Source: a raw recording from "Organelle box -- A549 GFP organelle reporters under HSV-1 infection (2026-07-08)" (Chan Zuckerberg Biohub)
The recording: live A549 human lung adenocarcinoma cells carrying one GFP-tagged organelle marker, on an Andor Dragonfly spinning-disk confocal. Four panels show one field. Top left: GFP-tagged TOMM70, marking the mitochondrial outer membrane, as a maximum projection that may not span the cells' whole depth. Top right: label-free phase reconstructed from brightfield, one plane. Bottom left: the channel for the virus's mCherry, one plane; no virus was added here. Bottom right: Hoechst (DNA), one plane. There are 7 frames, at 0, 3, 6, 9, 12, 15 and 18 h after virus was added to the infected wells; 0.351 µm per pixel. Cells can move, divide or detach unseen between frames. Fluorescence is shown with gamma 0.7 and fixed contrast; the brightest parts can saturate. Bleaching, drift and focus are not corrected.

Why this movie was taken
It is one of 18 uninfected fields (wells A3, D3) filmed with this marker, for comparison with 32 fields (wells B3, C3) given mCherry-tagged herpes simplex virus 1 at MOI 3. It was not chosen for what it shows and may be uneventful. Fields of one well may overlap and are not independent replicates.

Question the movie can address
Without virus, what do the mitochondria, nuclei and cells do over 18 h, and what, if anything, changes?

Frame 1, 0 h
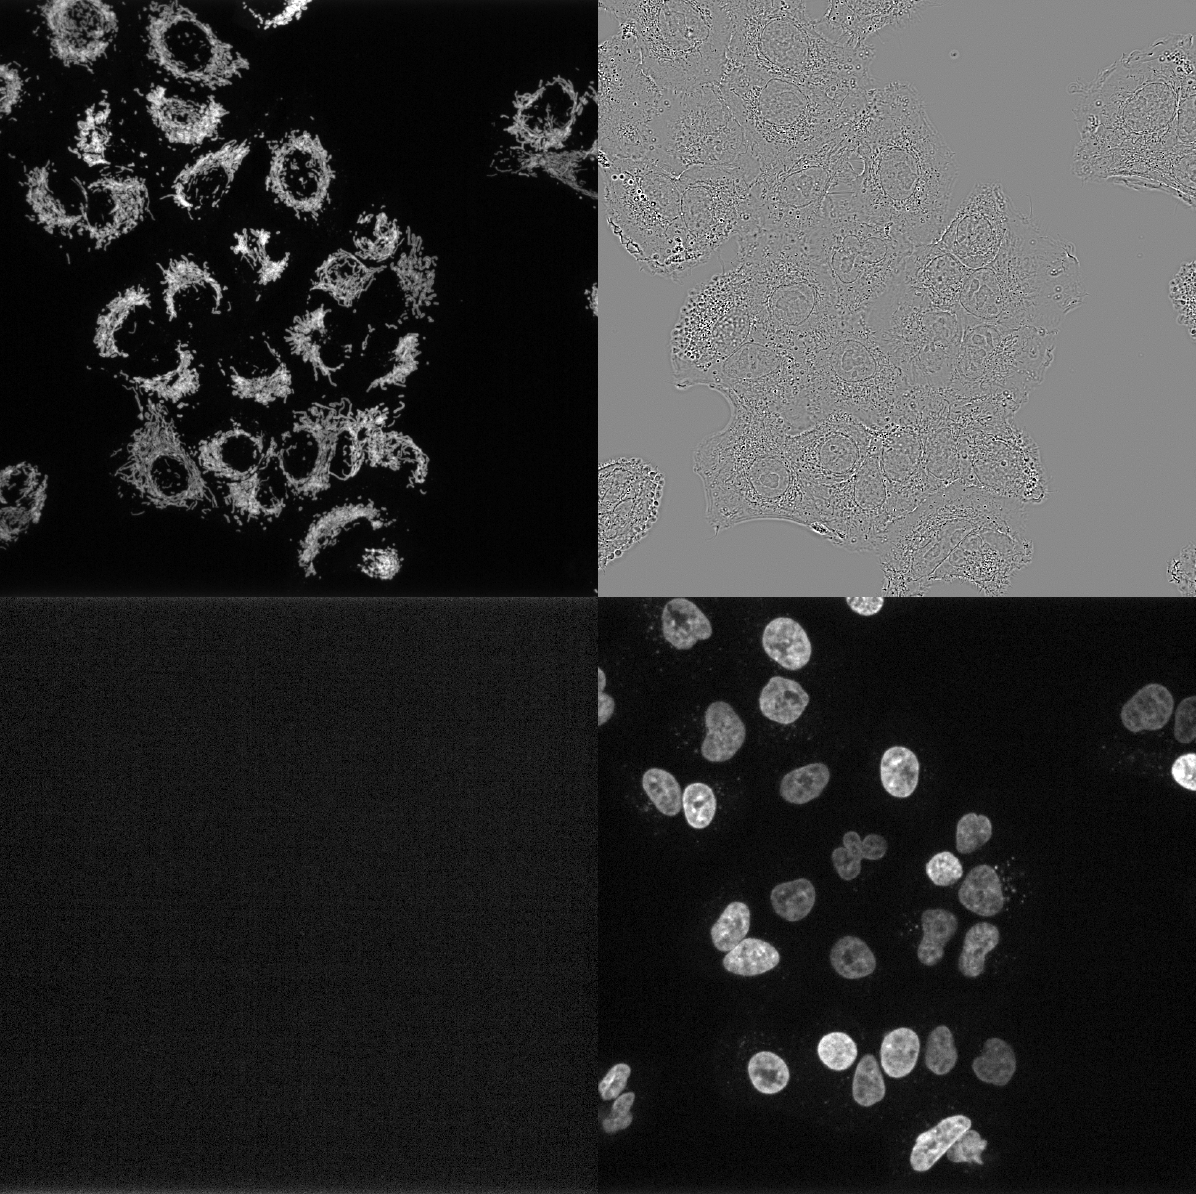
These A549 cells are a lung adenocarcinoma line that grows as flat epithelial islands, and they keep cycling and crawling while there is free surface around them. TOMM70 sits in the mitochondrial outer membrane, where it receives chaperone-bound precursor proteins for import, so its GFP tag outlines the organelle but does not report respiration or membrane potential. Mitochondria normally fuse, divide and travel on microtubules, so their layout reflects both metabolism and cell shape. In other work, HSV-1 reorganises mitochondria and the nucleus; this uninfected field shows how much changes through growth, crowding and repeated imaging alone.

At the start the cells are attached and mostly in interphase: nuclei have smooth outlines, textured chromatin and dark gaps that are probably nucleoli, and I see no clear mitotic figure. Mitochondria form threadlike networks that ring some nuclei and gather in a crescent on one side of others, probably toward the microtubule-organising centre. The population is already uneven. One cell has a three-lobed nucleus, several nuclei are indented, and a cell at the island's edge is packed with droplets or vesicles. At the lower margin a ragged nucleus accompanies compact mitochondria, possibly a stressed cell. Faint Hoechst specks outside nuclei could be mitochondrial DNA or dye in lysosomes. The mCherry channel shows only background, as expected without virus.

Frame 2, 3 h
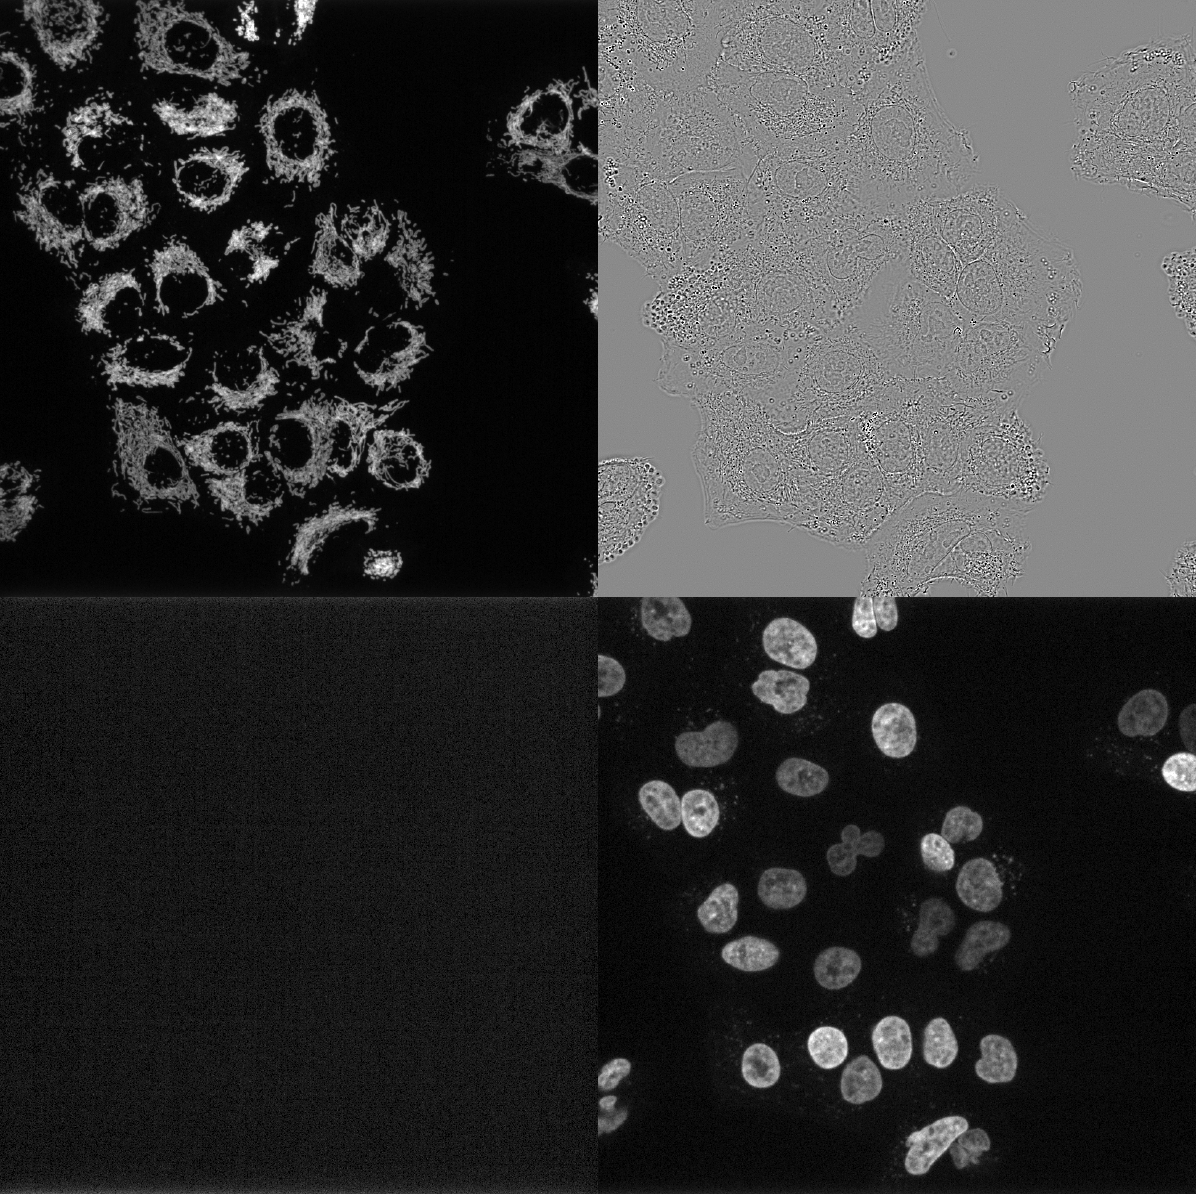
The island is spreading and remodelling, with no division I can be sure of: cells crawl outward while staying in contact, and cells now cover about 68% of the field, up from 64%. At the left margin a thin lamella now fills much of the notch below the droplet-rich cell, probably through actin-driven protrusion into free surface. Two nuclei that touched there have separated, and the kidney-shaped nucleus above has turned, so cell movement is carrying and rotating nuclei.

Mitochondria follow this rearrangement. Several crescents have extended into more complete rings around the nucleus, most clearly near the island's lower right, and the networks remain threadlike. Transport along microtubules and changing cell shape could both explain this; I see no general fragmentation.

One upper nucleus has become lobed, perhaps as neighbours or its cytoskeleton deform it. Two adjacent nuclei now stand at the top edge where one was visible; they may be daughters, but a cell moving into view would look the same. The three-lobed and ragged nuclei persist, the latter still beside compact mitochondria, so that suspected stressed cell is not visibly deteriorating quickly.

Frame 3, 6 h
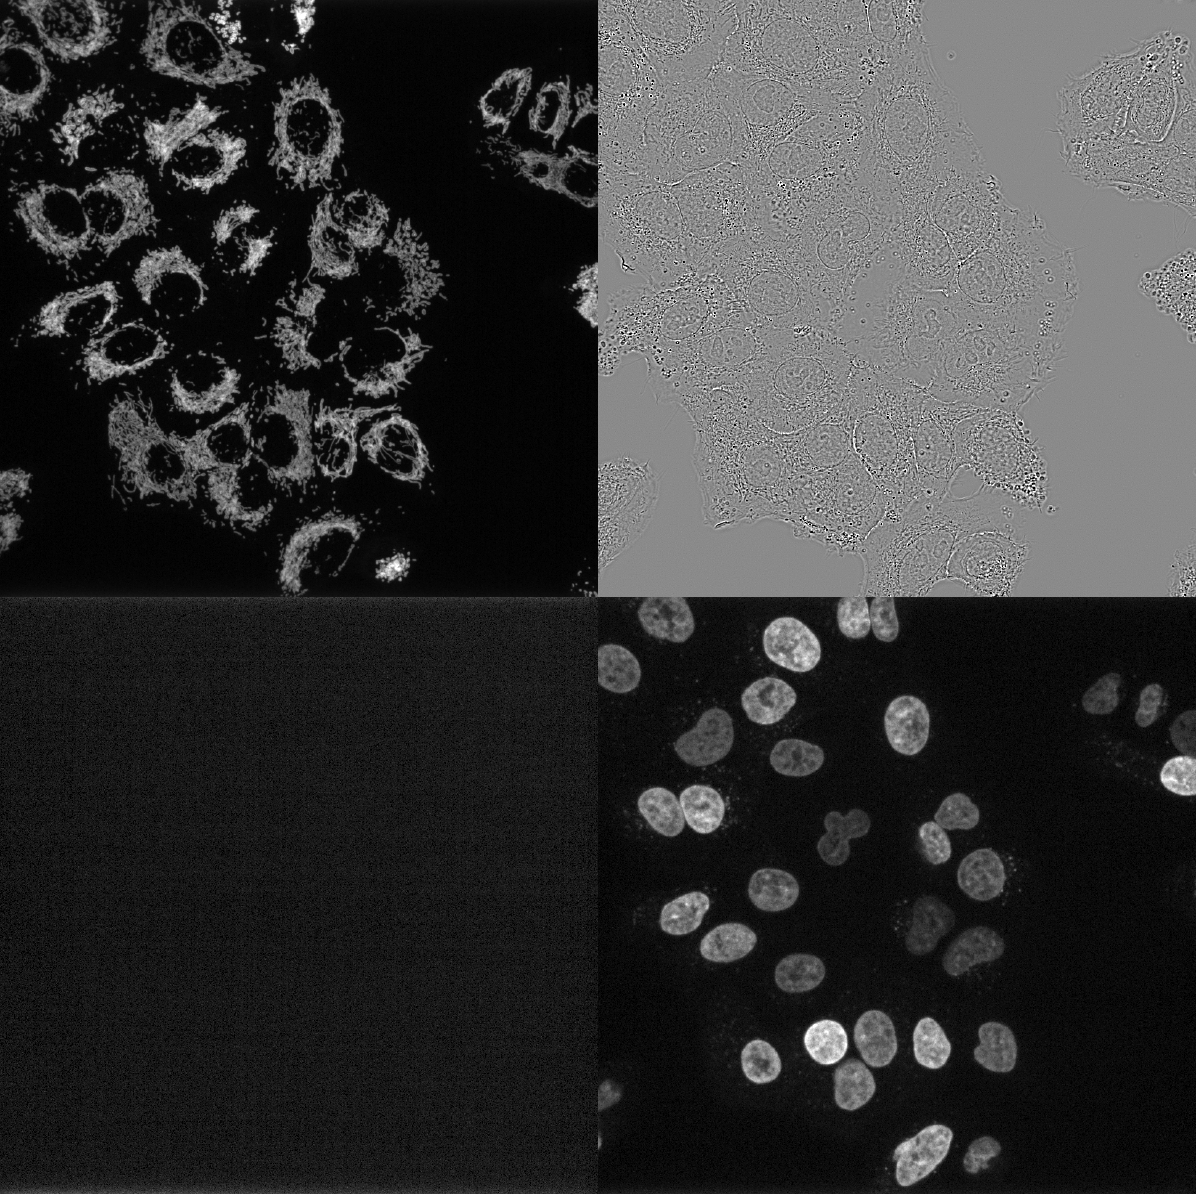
One cell in the small island at the upper right has very probably divided since 3 h. Two smaller nuclei now lie where one larger nucleus was, each ringed by its own mitochondria, and the phase image shows a boundary between the two cells. Mitosis itself fell between frames. In other mammalian cells, mitochondria typically fragment for division and fuse again afterwards; these daughters already have threadlike networks, so inheritance and any rebuilding would be finished within three hours.

Elsewhere, the droplet-rich cell has crawled outward, carrying its nucleus and mitochondria. The lobed upper nucleus has rounded into a smooth oval, so that deformation was reversible and probably mechanical. The three-lobed nucleus persists, with its mitochondria now in two clusters on opposite sides.

Mitochondrial shape varies by cell: two neighbours at the lower right contain long, curving filaments, whereas an edge cell above them has shorter rods. It has had such rods since 0 h, so they look like a lasting feature of this thin, spread cell, perhaps a different fission-fusion balance, rather than recent fragmentation. The compact cell at the lower margin is still there, and its ragged nucleus has separated from its neighbour's.

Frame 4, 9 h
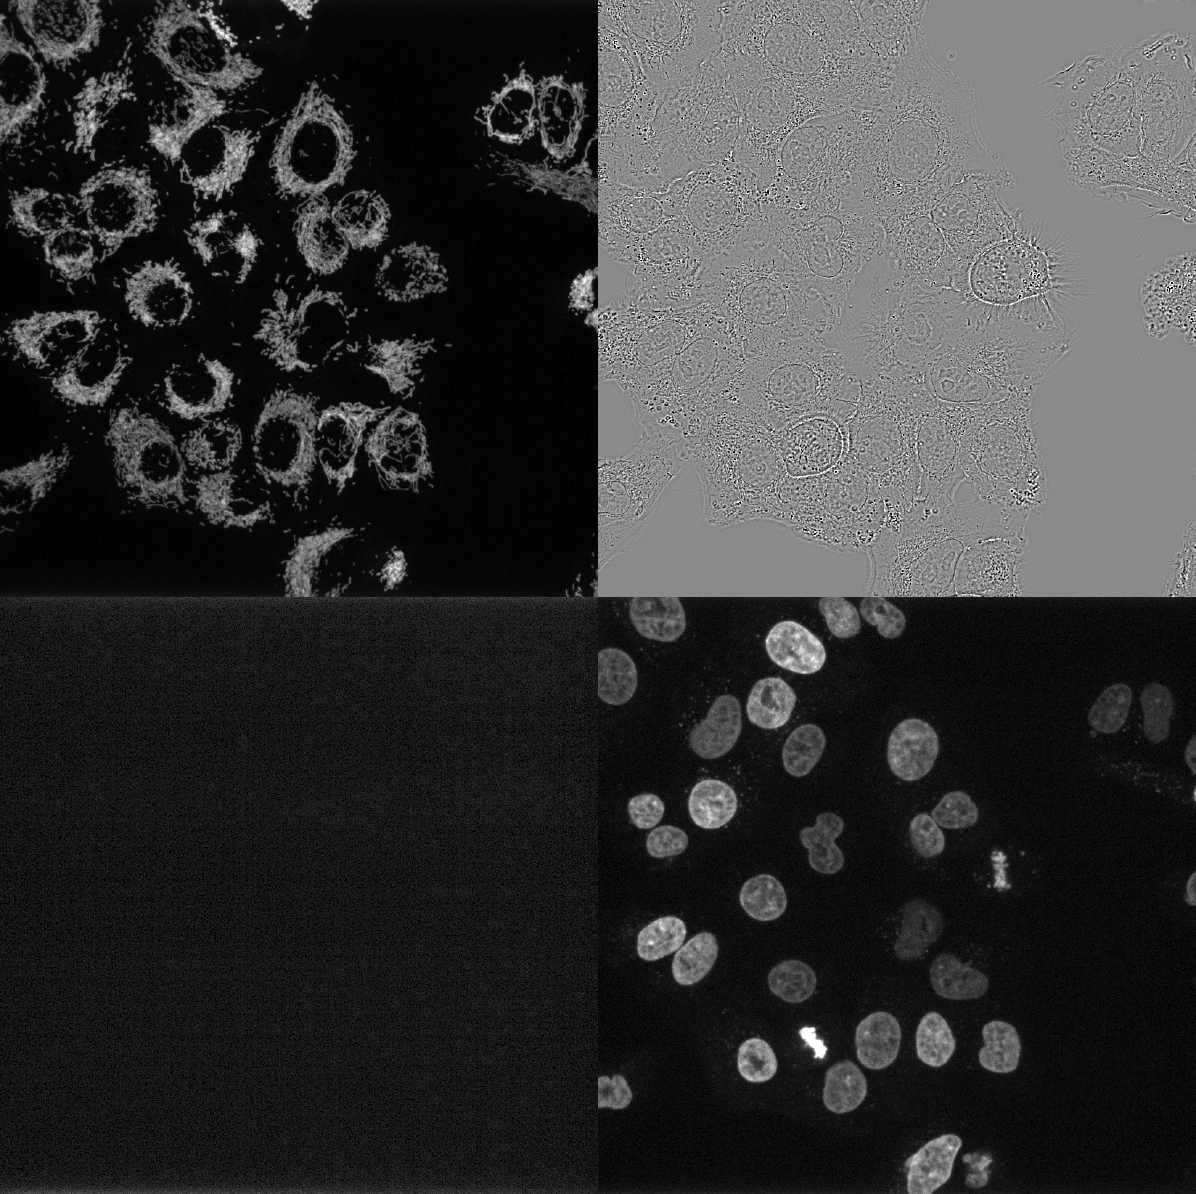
The population is actively cycling: two cells are in metaphase and a third has divided since 6 h. The right-edge cell and one near the island's bottom have aligned their chromosomes into dense plates. Both bodies have rounded up, and the edge cell remains tethered by radiating, probably actin-rich retraction fibres. At the left, one of two touching nuclei has been replaced by two small ones, each with its own mitochondria, so that cell very probably completed mitosis within three hours.

The edge cell's mitochondria, spread as short rods from 0 to 6 h, now form a compact shell of still shorter pieces around the spindle region. Cdk1-driven Drp1 fission is known to fragment mitochondria in mitosis (PMC3542011), but rods present nine hours earlier are too early to be a step of it. The other dividing cell appears to keep more threadlike pieces, so fragmentation is not uniform.

The three-lobed nucleus has drawn its lobes together into two broad ones joined by a waist, while still in interphase. The upper-right daughters' nuclei have enlarged, consistent with G1 growth and spreading. The suspected stressed cell's nucleus now looks more broken up, but its mitochondria persist.

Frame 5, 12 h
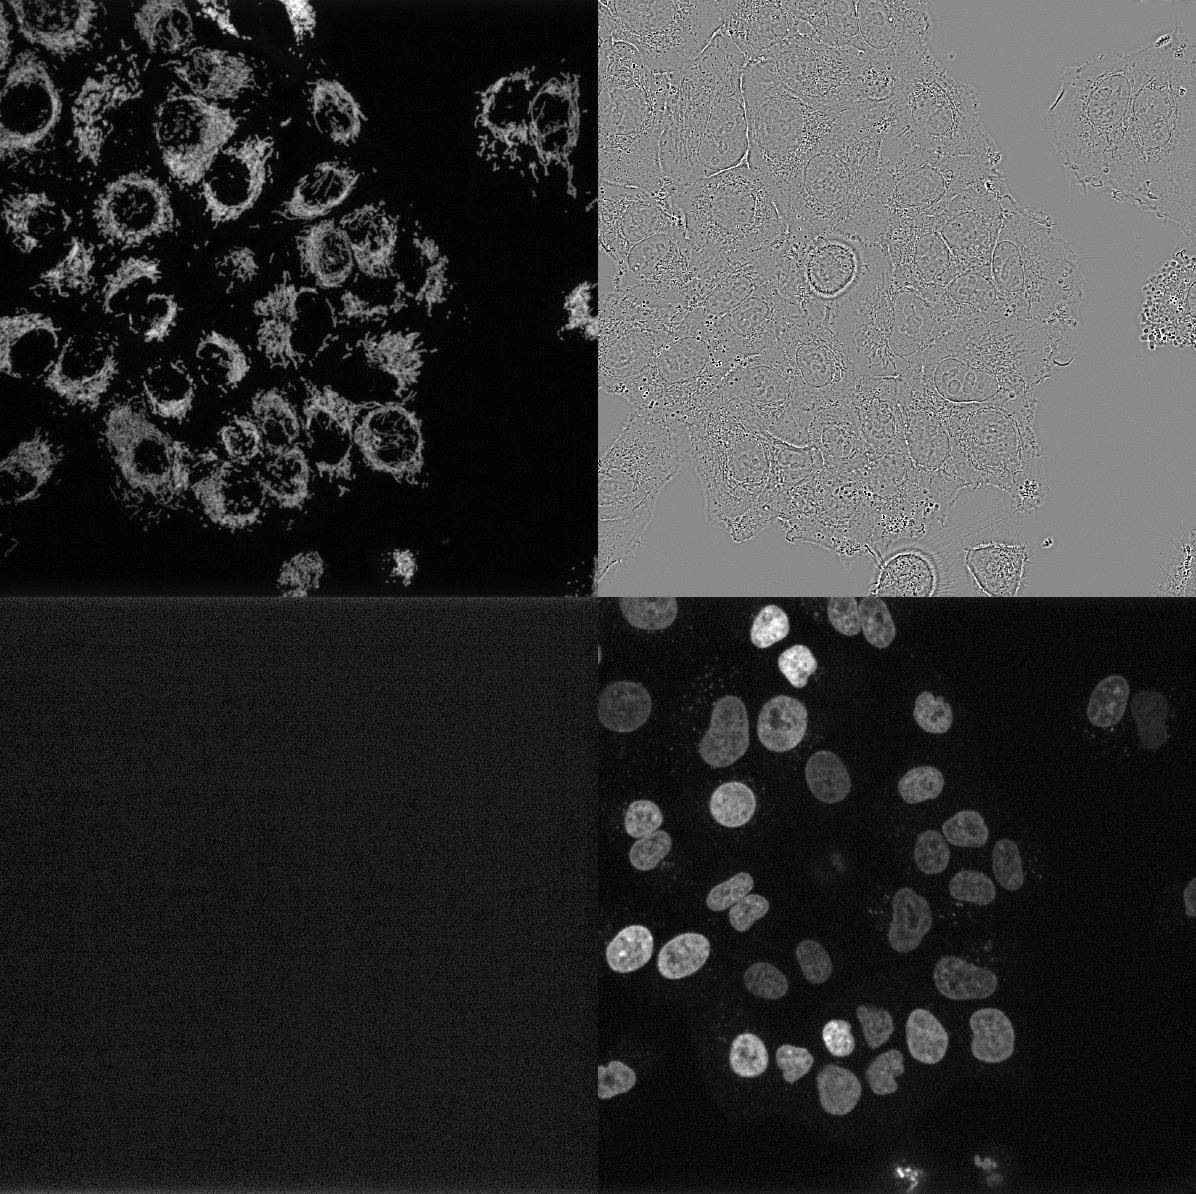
The island has entered a burst of division. Both metaphase cells from 9 h have very probably finished, each plate now replaced by a pair of small interphase nuclei. Five other single nuclei have also given way to close, similarly stained pairs, so about seven cells divided within three hours, five of them entirely between frames. Partial synchrony from plating or a medium change might explain the clustering, but one field cannot show that. So much cycling argues against imaging causing a general arrest.

Daughter mitochondria already form rings or crescents, and the edge cell's compact shell has been replaced by spread networks, so rearrangement after mitosis is rapid.

The cell with the three-lobed nucleus has rounded up, its DNA faint and probably lifted out of focus; it may be entering mitosis or detaching. At the lower margin, another cell has rounded with irregular, condensed chromatin and retraction fibres, probably in early or faulty mitosis. Its suspected stressed neighbour has contracted and now stands apart.

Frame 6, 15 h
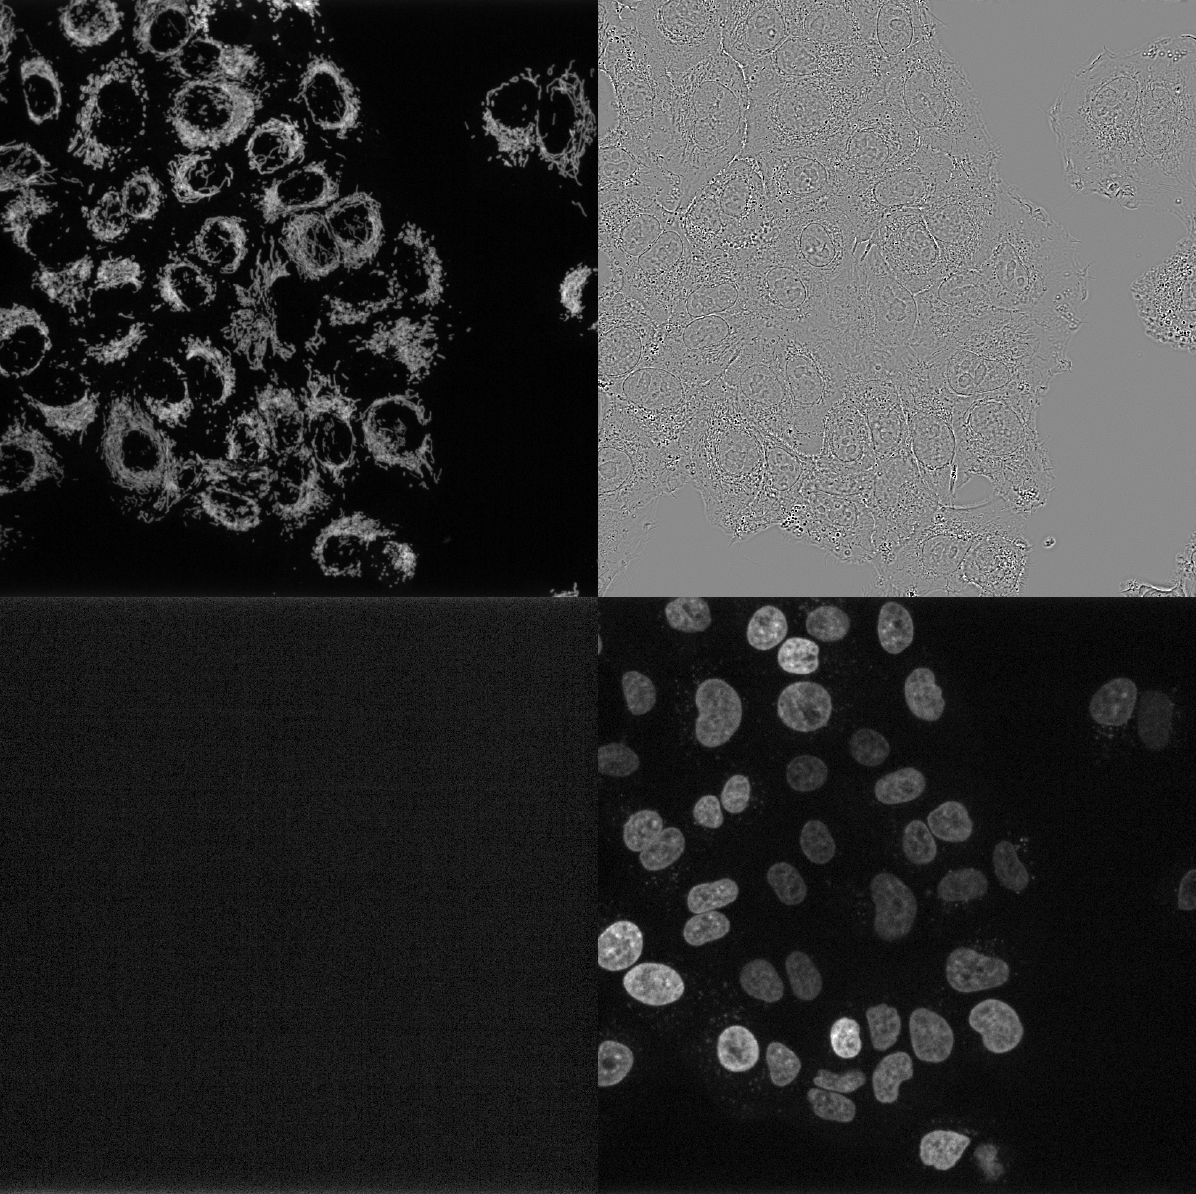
The burst of division continues: about five more cells have very probably divided since 12 h. The rounded cell that had the three-lobed nucleus was evidently in mitosis, not detaching. Two smooth oval nuclei now lie in its place, so a nucleus that had long been lobed did not prevent division, though equal chromosome sharing cannot be judged. Four other single nuclei, at the left edge, centre-left, upper centre and near the island's bottom, have also been replaced by smaller pairs.

The new daughters already have mitochondrial rings or crescents, and earlier pairs have moved apart. In a central cell still in interphase, mitochondria beside the kidney-shaped nucleus have stretched into long parallel filaments, probably along microtubules as the rounded neighbour divided and respread.

The rounded cell at the lower margin has flattened with one irregular nucleus of about 196 µm², against 316 µm² when last wholly in view at 6 h, with roughly half the Hoechst signal. That is daughter-sized, so it probably finished mitosis with its sister beyond the field edge; a cell that slipped out of mitosis should have kept all its DNA. It now touches the suspected stressed cell, whose mitochondria remain clumped.

